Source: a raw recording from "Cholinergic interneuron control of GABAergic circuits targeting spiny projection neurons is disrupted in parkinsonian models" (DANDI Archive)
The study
The authors ask how striatal cholinergic interneurons, which release acetylcholine, act on the GABAergic circuits that regulate spiny projection neurons, and compare healthy mice with mouse models of Parkinson's disease.

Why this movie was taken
It is one of many repeated trials measuring electrically evoked acetylcholine release in control and model mice. This one is a control male C57BL/6 mouse (mouse 2, slice 2, field 4, trial 2); any drug in the bath is not stated in the caption. A live 280 µm sagittal slice of striatum is imaged by two-photon microscopy (920 nm). GRAB-ACh3.0, a membrane sensor, brightens when it binds extracellular acetylcholine. Left: fluorescence, fixed contrast. Right: dF/F against the 3 s before the pulse, more heavily smoothed, black -20% to white +150%. The field is a disc 50 µm across (0.13 µm per displayed pixel); corners and central dot are unscanned. The clip has 149 frames, about 0.05 s apart, 0 to 7.603 s. One electrical pulse is logged at 4.95 s, from a bipolar electrode outside the field. Frames are smoothed over 3 in time, which blurs fast onsets; flicker is photon noise. Motion and bleaching are uncorrected.

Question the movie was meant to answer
Does the acetylcholine signal change around the pulse, and if so when, where, how much and for how long?

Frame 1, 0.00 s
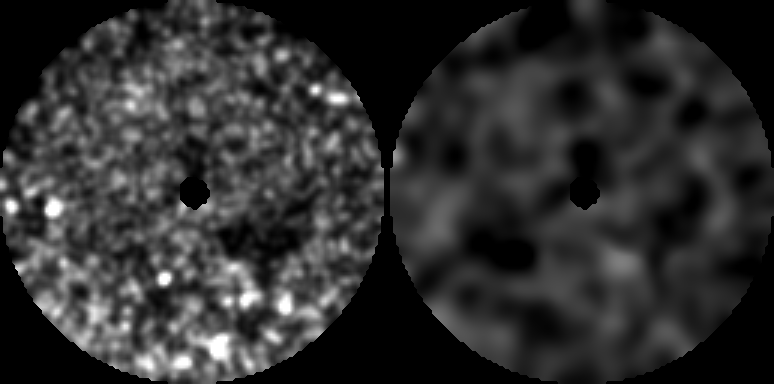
The striatum is at rest here, five seconds before the pulse, and its neuropil shows no organised acetylcholine transient. Cholinergic interneurons are only about 1-2% of striatal neurons, but their dense axons supply most of the local acetylcholine. Many keep firing spontaneously in slices, and acetylcholinesterase rapidly breaks down what they release, while muscarinic autoreceptors restrain further release. The transmitter acts through nicotinic receptors on GABAergic interneurons and dopamine axons, and through muscarinic receptors on spiny projection neurons, among other targets.

GRAB-ACh3.0, built on a muscarinic receptor, marks the membranes of expressing cells and reports acetylcholine just outside them. Its fine, speckled baseline fits tangled dendrites and axons too thin to separate. A dim gap about 13 µm across, just off the centre, is probably an unlabelled or sensor-poor cell body. The brightest puncta could be sensor-rich membrane or autofluorescent material, so they do not by themselves mark release sites.

Patchy dF/F, mostly near or modestly above baseline, is what photon noise would give in one frame; any slight overall excess could be early bleaching, and steady tonic acetylcholine would be hidden in the baseline. The pulse will test how much acetylcholine local axons release when driven together, and how quickly it is cleared.

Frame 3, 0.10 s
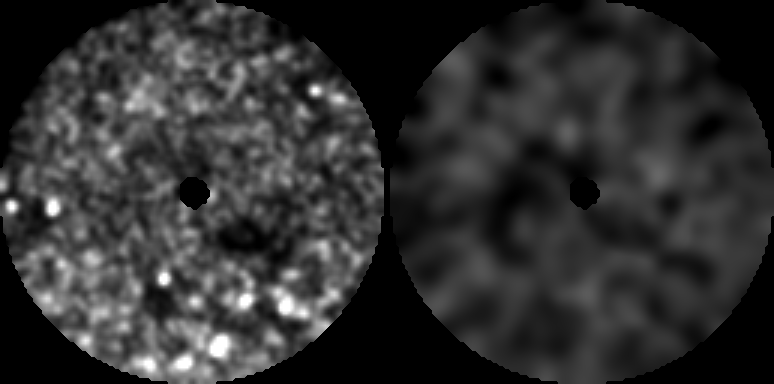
The striatum stays at rest over this tenth of a second, with no visible organised release of acetylcholine. A real release event should brighten GRAB-ACh3.0 over roughly a tenth of a second and fade more slowly, because the sensor has to let go of its transmitter; in other preparations that takes several hundred milliseconds or more. The weak dF/F patches instead rearrange from frame to frame, and the few that persist briefly, such as one near the centre, are no stronger than the rest and share data through the smoothing over time. Photon noise explains them best.

The brightest puncta and the dim gap stay in place, and dF/F does not rise over them, which supports reading them as fixed structure. Spontaneous firing by cholinergic interneurons is not excluded: scattered release that is quickly hydrolysed could be lost in this noise, and steady tone would be part of the baseline.

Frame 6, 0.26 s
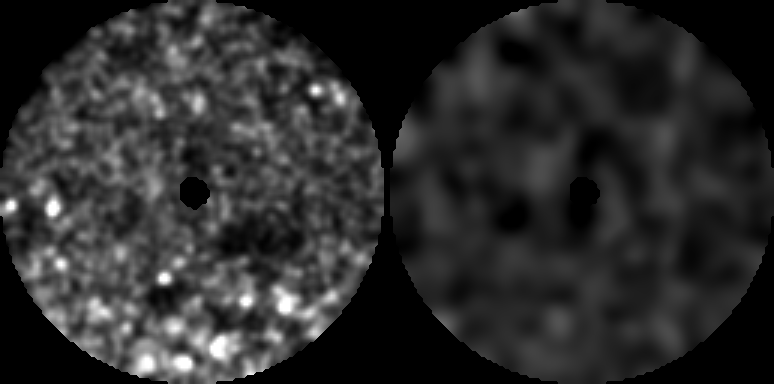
The striatum remains at rest, and its cholinergic axons show no organised acetylcholine release over these 160 ms. Cholinergic interneurons in slices typically fire at a few spikes per second, so each would fire about once or not at all in this time. Unsynchronised release from their overlapping axons would probably be too small and scattered to see here. The weak dF/F ridges beside the centre and toward the upper edge shift or dissolve between frames, as expected of smoothed photon noise rather than transmitter spreading from a site.

GRAB-ACh3.0 dF/F looks slightly lower overall than at 0.10 s and closer to baseline. That small drift weakly favours early bleaching or settling of the fluorescence, although noise or a modest fall in acetylcholine tone could look the same. The bright puncta and the probable cell-body gap persist, so the same patch of neuropil is still being sampled.

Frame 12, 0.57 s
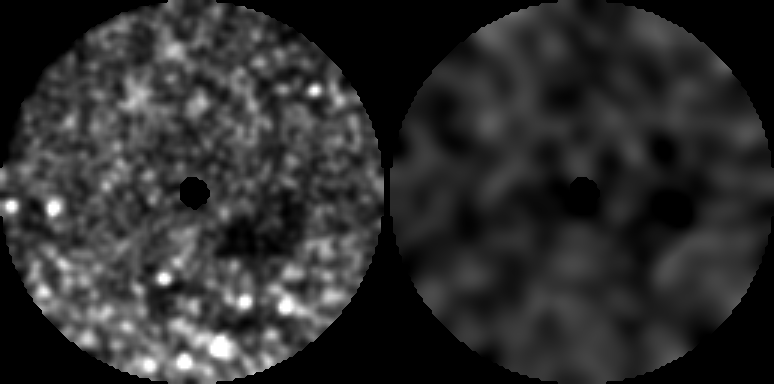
The striatal neuropil remains at rest, with no acetylcholine transient that stands out from noise over these 310 ms. Each spontaneously active cholinergic interneuron would probably have fired about once in this time, so the lack of a field-wide rise argues against a large synchronous discharge of their axons, though it leaves room for sparse, unsynchronised release.

The strongest local GRAB-ACh3.0 excess, at one edge of the field around 0.36 s, weakens within about a tenth of a second and does not spread inward. That is faster than this sensor usually lets go of acetylcholine, so edge noise is the likelier cause. Dark dF/F spots also come and go, including one beside the probable cell body, where little sensor signal makes the ratio noisy; they need not mean acetylcholine fell.

Overall dF/F rebounds from its dip at 0.26 s and averages about 6% above the reference here, against about 7% over the first 0.3 s. A slow slide of this kind, with brief flicker on top, fits early bleaching better than a change in acetylcholine tone.

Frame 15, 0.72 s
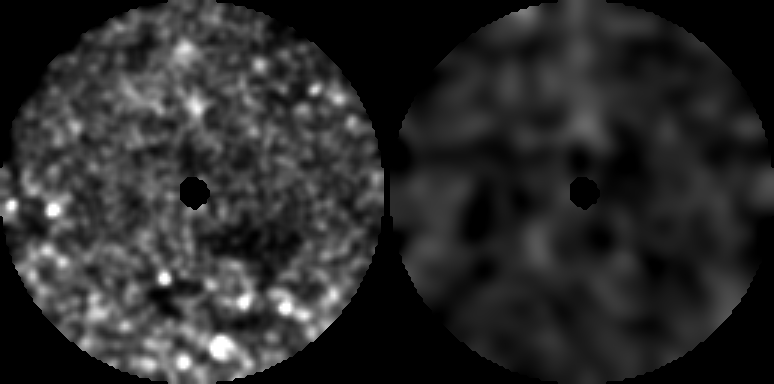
The striatal neuropil stays at rest over these 150 ms, and no acetylcholine release stands out from noise. The nearest thing to a candidate is a weak GRAB-ACh3.0 excess a few micrometres from the centre, which is present from about 0.62 s and strongest at 0.72 s, where the fluorescence also has a small brighter spot. A few varicosities releasing together could in principle look like this. However, the excess changes shape and position between frames instead of growing from one site, it is no stronger than earlier patches, and smoothing over time makes neighbouring frames resemble each other. Noise is therefore more likely. True release should hold its place and decay over several hundred milliseconds, so the next few frames can test this.

The rest of the field remains near baseline, so there is still no sign of cholinergic axons firing in synchrony.

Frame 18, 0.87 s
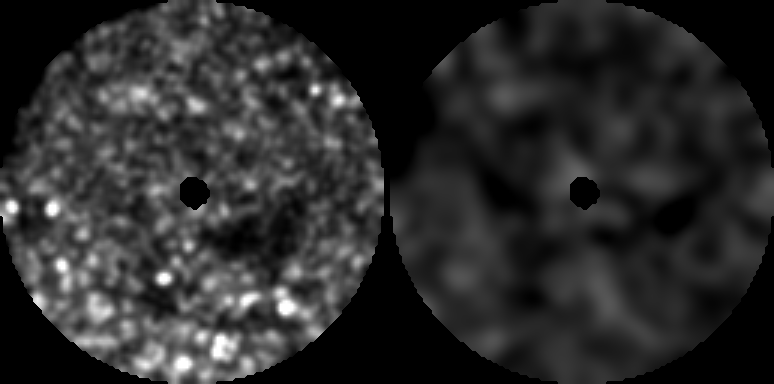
The neuropil remains at rest, and the candidate from 0.72 s fails its test. The GRAB-ACh3.0 excess near the centre weakens by 0.77 s and is gone by 0.82 s, about a tenth of a second later. Acetylcholinesterase could clear transmitter that quickly, but the sensor would probably release it more slowly, so photon noise is the better explanation.

A second weak excess, nearly 20 µm from the centre, keeps roughly the same place from 0.77 to 0.87 s, with slightly brighter fluorescence beneath it. A small cluster of varicosities releasing spontaneously could do this, but the patch is no stronger than earlier ones, and smoothing makes frames this close together share data. It is not yet evidence of release.

The excess now beside the centre and the dark dF/F spots near the probable cell body also change shape between frames. Nothing rises across the field, so the cholinergic axons still show no synchronous discharge.

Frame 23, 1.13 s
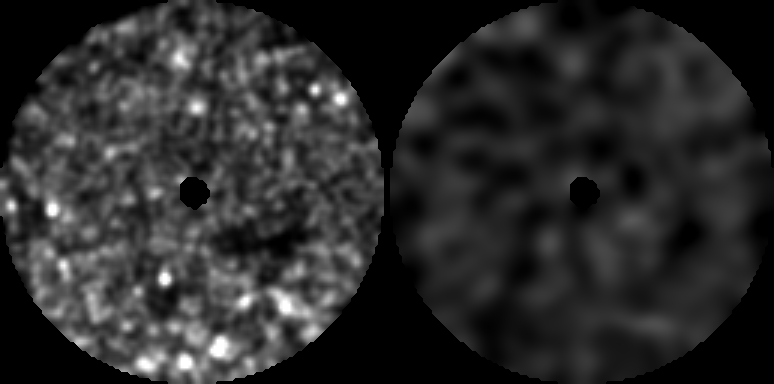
The striatal neuropil stays at rest, and the second candidate for spontaneous acetylcholine release now fails as well. The GRAB-ACh3.0 excess nearly 20 µm from the centre weakens by 0.92 s and is not distinguishable by 0.98 s, without the slow decay expected as the sensor releases its ligand. The excess beside the centre also breaks up, so photon noise remains the better explanation for both.

A dark dF/F spot at the edge of the probable cell body is more persistent, lasting until about 1.08 s and shrinking by 1.13 s. A local fall in acetylcholine cannot be ruled out, but the scarce sensor signal there makes the ratio unreliable, and slight tissue movement could contribute.

The rest of the field stays near baseline. Over more than a second, the cholinergic axons have shown no field-wide synchronous release, though sparse firing and steady tone could still be hidden.

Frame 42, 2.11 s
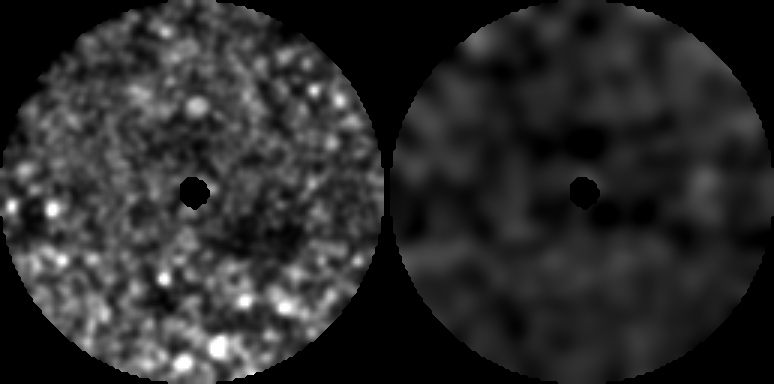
The striatal neuropil stays at rest for another second, and cholinergic axons show no synchronous acetylcholine release. Spontaneously active interneurons would probably have fired several times each, so any such firing is too sparse, or its transmitter too quickly hydrolysed, to lift the GRAB-ACh3.0 signal across the field.

The broadest local excess so far, roughly 14 µm across, lies between the centre and one edge at 1.44 s. A small axon cluster releasing together could look like this, but the patch is weak and no longer recognisable at 1.64 s, without the lingering decay expected of the sensor. Noise remains likelier. An edge patch at 1.64 s reappears nearby at 2.11 s without spreading inward, so it too is weak evidence for release.

The tissue has now entered the 3 s reference period, which began near 1.95 s. Its dF/F looks similar before and after that point, which argues against a large change in acetylcholine tone or strong bleaching over this interval; steady tone itself remains hidden in the baseline.

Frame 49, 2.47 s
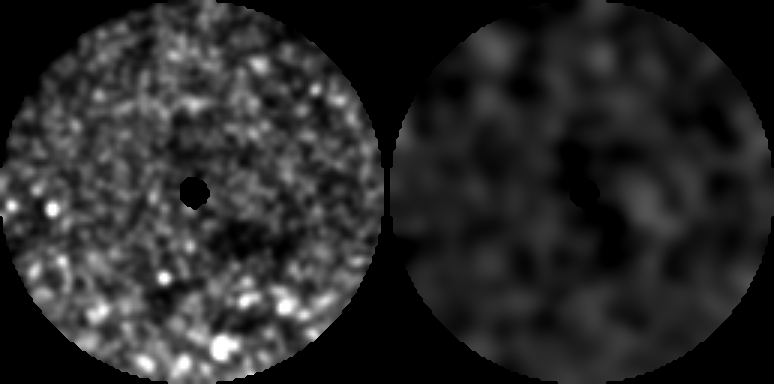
The striatal neuropil is still at rest, and cholinergic axons show no synchronous acetylcholine release over these 360 ms. A weak GRAB-ACh3.0 excess nearly 20 µm from the centre at 2.11 s has lost its shape by 2.21 s, again without the slow decay expected of the sensor.

A new excess forms beside the probable cell body from 2.41 to 2.47 s. Varicosities near that cell could be releasing, but the patch is no stronger than earlier ones and borders a dark dF/F area, where scarce sensor signal makes the ratio unreliable. A round bright structure about 3 µm across at 2.11 s looks smaller and dimmer by 2.31 s, but its brightness stays within its usual flicker and has largely recovered by 2.47 s. The tissue pattern shows no measurable sideways shift, so photon noise explains these changes without tissue movement or any change in acetylcholine.

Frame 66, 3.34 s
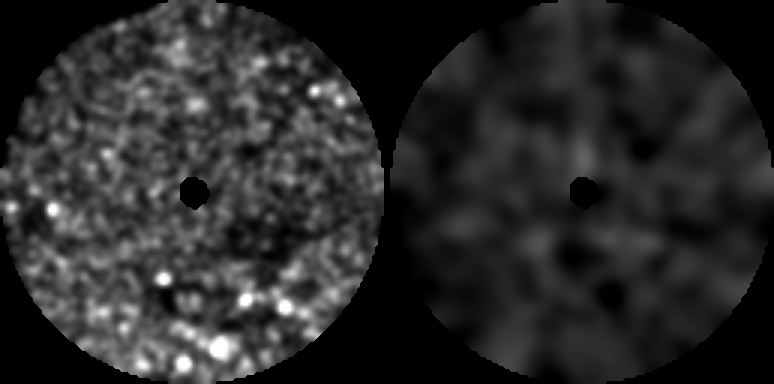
The striatal neuropil remains at rest, and no synchronous acetylcholine release from cholinergic axons is visible over these 870 ms. The GRAB-ACh3.0 excess beside the probable cell body is gone by 2.62 s, but a broader, weak one appears in nearly the same place, about 10 µm from the centre, at 2.77 to 2.88 s and is lost by 3.03 s. Repeated release from a few varicosities could recur at one site like this. However, its shape differs each time and each loss is faster than the sensor usually unbinds, so noise remains likelier. A compact spot near the edge at 3.19 s is also gone by 3.34 s.

Most of the brightest puncta and the cell-body gap keep their places, so any tissue movement is small and not a steady drift. These frames lie within the reference period, so near-zero average dF/F here partly follows from the calculation and cannot show that acetylcholine tone is low.

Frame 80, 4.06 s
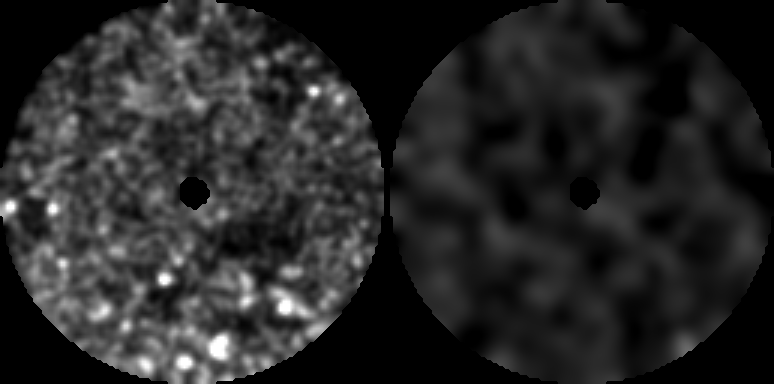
The striatal neuropil is still at rest 0.9 s before the pulse, and cholinergic axons show no synchronous acetylcholine release over these 720 ms. Weak GRAB-ACh3.0 excesses recur within several micrometres of the centre at 3.34, 3.60 and 3.80 s, but they shift and change shape, and by 4.06 s none stands out. A patch near the probable cell body at 3.60 s is also lost by 3.70 s. Noise remains the best explanation, although sparse release could still be hidden.

The puncta flicker in brightness while most hold their positions, and the cell-body gap persists, so there is no sign of a large tissue shift.

This quiet matters for the coming test. In other striatal work, evoked acetylcholine release is depressed for a time after a preceding release event, partly through muscarinic autoreceptors. With no detectable burst here, the terminals probably approach the pulse without such recent depression, although tonic autoreceptor restraint could remain.

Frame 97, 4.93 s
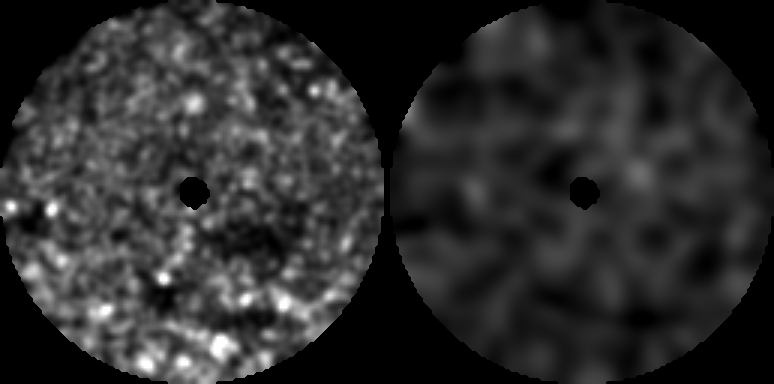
The striatal neuropil is quiet until the pulse, and cholinergic axons show no synchronous acetylcholine release from 4.06 to 4.78 s. Weak GRAB-ACh3.0 excesses, such as a pair flanking a dark spot near the centre at 4.21 s, are gone by the next sampled time. A small punctum about 13 µm from the centre recurs from 4.37 s onward without a matching dF/F focus, so it is more likely stable fluorescent material than a release site.

At 4.93 s acetylcholine release has begun. Mean dF/F across the whole field has stepped up by about 5% from a level that had been steady to within about 1% for half a second, and every sector of the disc has risen. The 4.93 s image also carries light from just after the 4.95 s pulse, through its own scan time and the temporal smoothing, so this is the evoked onset and not release that anticipated the pulse. A rise shared by the whole field is what many cholinergic axons firing together would give. A compact excess about 8 µm from the centre began to form slightly before the field rose, so it is more likely noise riding on the response than its source.

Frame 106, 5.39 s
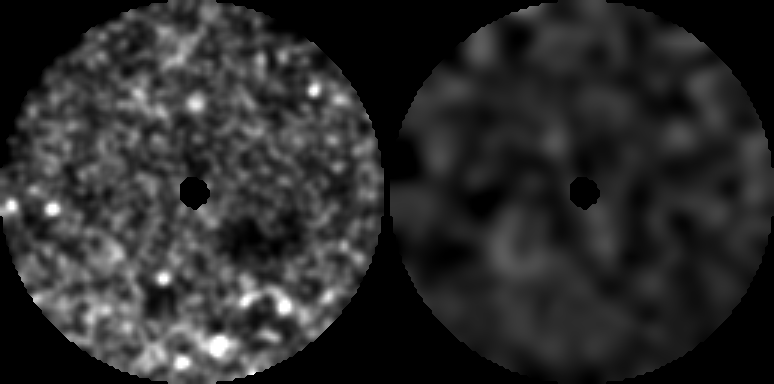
The pulse drives cholinergic axons across the field to release acetylcholine together, and the neuropil answers with a small but clear transient. GRAB-ACh3.0 peaks by 4.98 to 5.03 s, within about a tenth of a second of the pulse, at roughly 11% above the slowly bleaching pre-pulse trend, more than ten times the flicker of the field average. It falls to about half by 5.29 s and is still near 5% at 5.39 s. Release itself is over within milliseconds; the fall reflects acetylcholinesterase and diffusion removing transmitter and the sensor letting go of it. In striatal slices, inhibiting the enzyme prolongs this sensor's signal (PMC13449880), which supports a role for hydrolysis in the decay.

Every sector of the disc rises, by about 5 to 19% over 5.0 to 5.2 s. The broad excess roughly 20 µm across on one side of the centre is the strongest part of the response, beyond the unevenness noise would give, so more axons may have been recruited there or more responsive sensor may lie there. The brightest puncta do not rise with the neuropil, which makes autofluorescent or unresponsive material likelier than working sensor.

The response is weak by the standards of this sensor. The pulse may have recruited few axons, release may be held down by autoreceptors or recent stimulation, little responsive sensor may be present, or an unstated drug may act; this trial cannot separate these.

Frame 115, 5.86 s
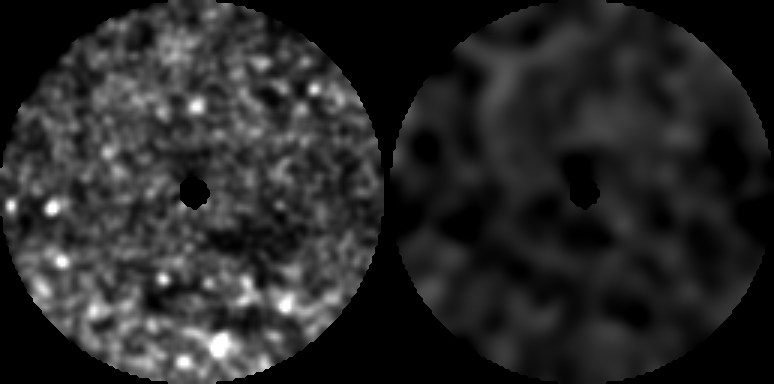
The evoked acetylcholine signal finishes clearing here, and no delayed burst follows. GRAB-ACh3.0 across the field is still about 5% above its pre-pulse trend at 5.39 s, about half of its peak, averages 2 to 3% over 5.40 to 5.55 s, and is lost in the ordinary flicker from 5.55 s, some 0.6 s after the pulse. The whole fall fits a single decay with a time constant of roughly 0.35 s (about 0.26 to 0.39 s). Because the sensor lags behind the transmitter, free acetylcholine has probably fallen faster than this.

The local patches sit on that fading tail. One from 5.39 s breaks up by 5.55 s, a weak excess at one margin lasts from about 5.65 to 5.75 s without spreading inward, and the curved ridge at 5.86 s is no stronger than earlier noise, so none is good evidence for a second release.

Dark dF/F patches are scattered and shifting. In other striatal work, cholinergic interneurons can pause after excitation, but after 5.55 s the field average lies on the extrapolated bleaching trend within about 1%, so no coherent fall in acetylcholine tone shows. The probable cell-body gap persists and the tissue pattern has hardly shifted, so the same neuropil is still being sampled.

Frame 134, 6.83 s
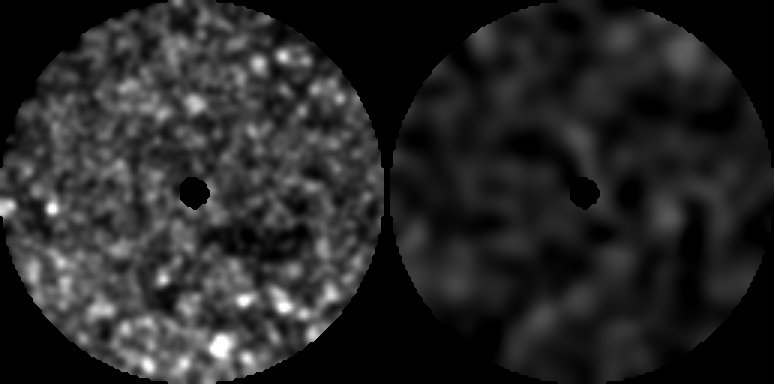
The striatal neuropil is back at its resting level from 0.9 to 1.9 s after the pulse, with no second wave of acetylcholine release and no sustained change in tone. In other work, excited cholinergic interneurons can pause and then fire a rebound. A coordinated rebound in these axons should lift GRAB-ACh3.0 across the field, and a long pause might lower it if resting tone is high enough to detect. Mean dF/F is now 2 to 3% below the reference, but that is where the bleaching before the pulse would have carried it, to within about 1%. The pulse therefore produced one brief release event whose after-effects on firing, if any, are too small or too scattered to see here.

Compact excesses beside the centre at 6.16 s and about 8 µm away at 6.52 s are each lost by the next sampled time. One about 13 µm from the centre holds its place at 6.68 and 6.83 s, far enough apart that smoothing alone need not link them. Local spontaneous release is possible, but it is weak and borders the sensor-poor probable cell body, where the ratio is unreliable.

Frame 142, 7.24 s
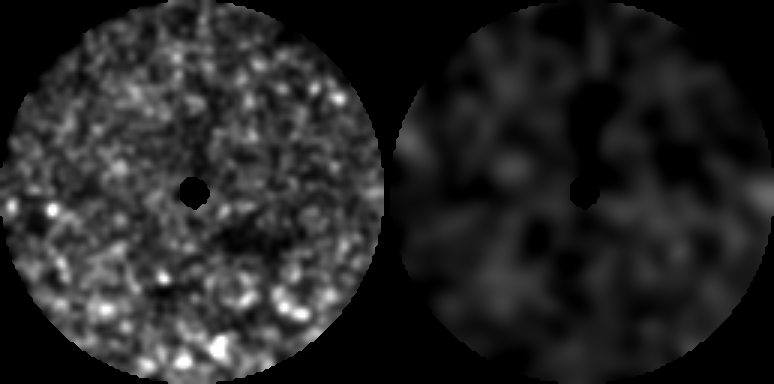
The striatal neuropil remains at rest 1.9 to 2.3 s after the pulse, with no delayed, field-wide acetylcholine release. The possible local source beside the probable cell body fades from 6.88 s and has no stable focus by 7.04 s, so its earlier recurrence is not convincing evidence of spontaneous release. A rim excess lasts from 6.83 to 6.99 s without spreading inward, and one touching the unscanned centre at 7.04 to 7.09 s is gone by 7.19 s. Both lie where the scan ends and noise is hardest to judge.

GRAB-ACh3.0 dF/F drops beside the centre by 7.19 s, with dimmer fluorescence there, but the dark area changes shape by 7.24 s. A pause in cholinergic firing should lower tone more broadly and, because the sensor unbinds slowly, more gradually. Noise or slight focal movement fits better; a short, process-like bright segment near the margin also appears around 6.99 to 7.09 s and then fades, without a clear matching dF/F rise.

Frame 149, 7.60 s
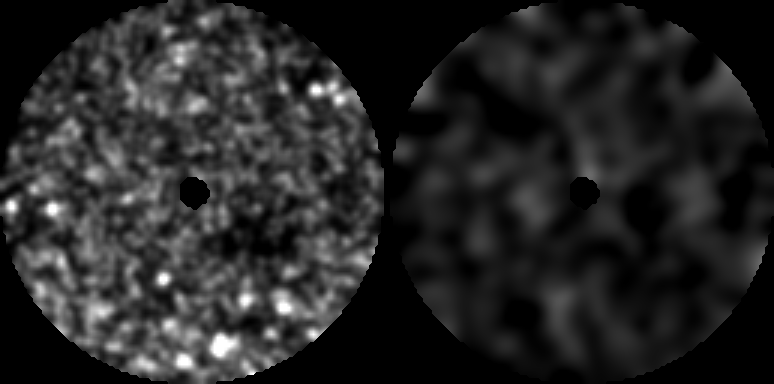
The striatal neuropil ends the recording at rest, 2.3 to 2.65 s after the pulse, with no late acetylcholine release. The GRAB-ACh3.0 drop beside the centre at 7.24 s has largely filled in by 7.29 to 7.35 s, too fast and too local for a pause in cholinergic firing, so noise is now its best explanation. A rim excess weakens from 7.29 s and is gone by 7.50 s without spreading inward. The patchier dF/F at 7.60 s has bright and dark areas together, as noise would, probably increased because the last frame has no later frame to smooth with.

Mean dF/F here is 2 to 4% below the reference, which continues the slow bleaching and need not mean that acetylcholine tone fell. The probable cell-body gap and several puncta persist, so the same neuropil was sampled throughout. In this trial the pulse evoked one small, brief acetylcholine transient that had cleared long before this point, and nothing follows it. Why it was small stays open: limited axon recruitment, restrained release, little responsive sensor or a drug could each explain it.

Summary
Striatal cholinergic interneurons supply most local acetylcholine through dense axons. Acetylcholinesterase clears it quickly, and muscarinic autoreceptors restrain further release. GRAB-ACh3.0 reports transmitter just outside the membranes of expressing cells. From 0 to 4.9 s the neuropil stayed at rest while its fluorescence slid by nearly 10%, most of it in the first two seconds, as bleaching would do. Weak local dF/F excesses, such as those at 0.72 and 2.47 s, behaved like smoothed photon noise; sparse firing and steady tone could still be hidden. At the 4.95 s pulse the whole field brightened together, peaking about 11% above trend by 4.98 to 5.03 s and fading by about 5.55 s. Any one image hides this because each patch flickers nearly as much, but averaging the field makes it clear. From 5.6 to 7.6 s there was no second release and no coherent drop in tone beyond the bleaching.

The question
Yes: acetylcholine rises at the pulse. When: the rise is under way at 4.93 s, an image that includes light from after the pulse, and peaks within about 0.1 s; smoothing prevents a finer onset. Where: across the disc, in all eight sectors, but unevenly, from about 5 to 19% over 5.0 to 5.2 s, strongest on one side of the centre. How much: about 11% of the field's fluorescence at peak, more than ten times the flicker of the field average. How long: half gone by 5.29 s, time constant roughly 0.35 s, lost in noise about 0.6 s after the pulse. The response is small: the same measurement gives about 17% in another slice of this mouse and about 93% in single trials from two other control mice. Why it is small is not shown.

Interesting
First, the two trials from this mouse respond several times less than those from two other control mice, and a trial from a Parkinson's model mouse also rises by more than 80%. Few recruited axons, restrained release, little responsive sensor or a drug could do this. I am confident of the size difference between these trials but not of its cause. Adding saturating acetylcholine would test the sensor, and a series of stimulus strengths would test recruitment.

Second, the brightest puncta kept their places and did not rise with the pulse (about -1%, uncertain by some 1%), while the surrounding neuropil rose about 11%. They are therefore more likely autofluorescent material such as lipofuscin, or sensor that cannot see extracellular acetylcholine, than sensor-rich membrane. I am moderately sure. Spectral imaging or unlabelled tissue would separate these.

Third, the response was uneven across 50 µm, more so than noise allows, whereas the two strong control trials were nearly uniform. Weak stimulation may leave some axons silent, or responsive sensor may be patchy. My confidence is low, as this is one trial. Averaging repeated trials in this field would show whether the same side always leads, and tetrodotoxin would confirm that the signal needs axonal spikes.

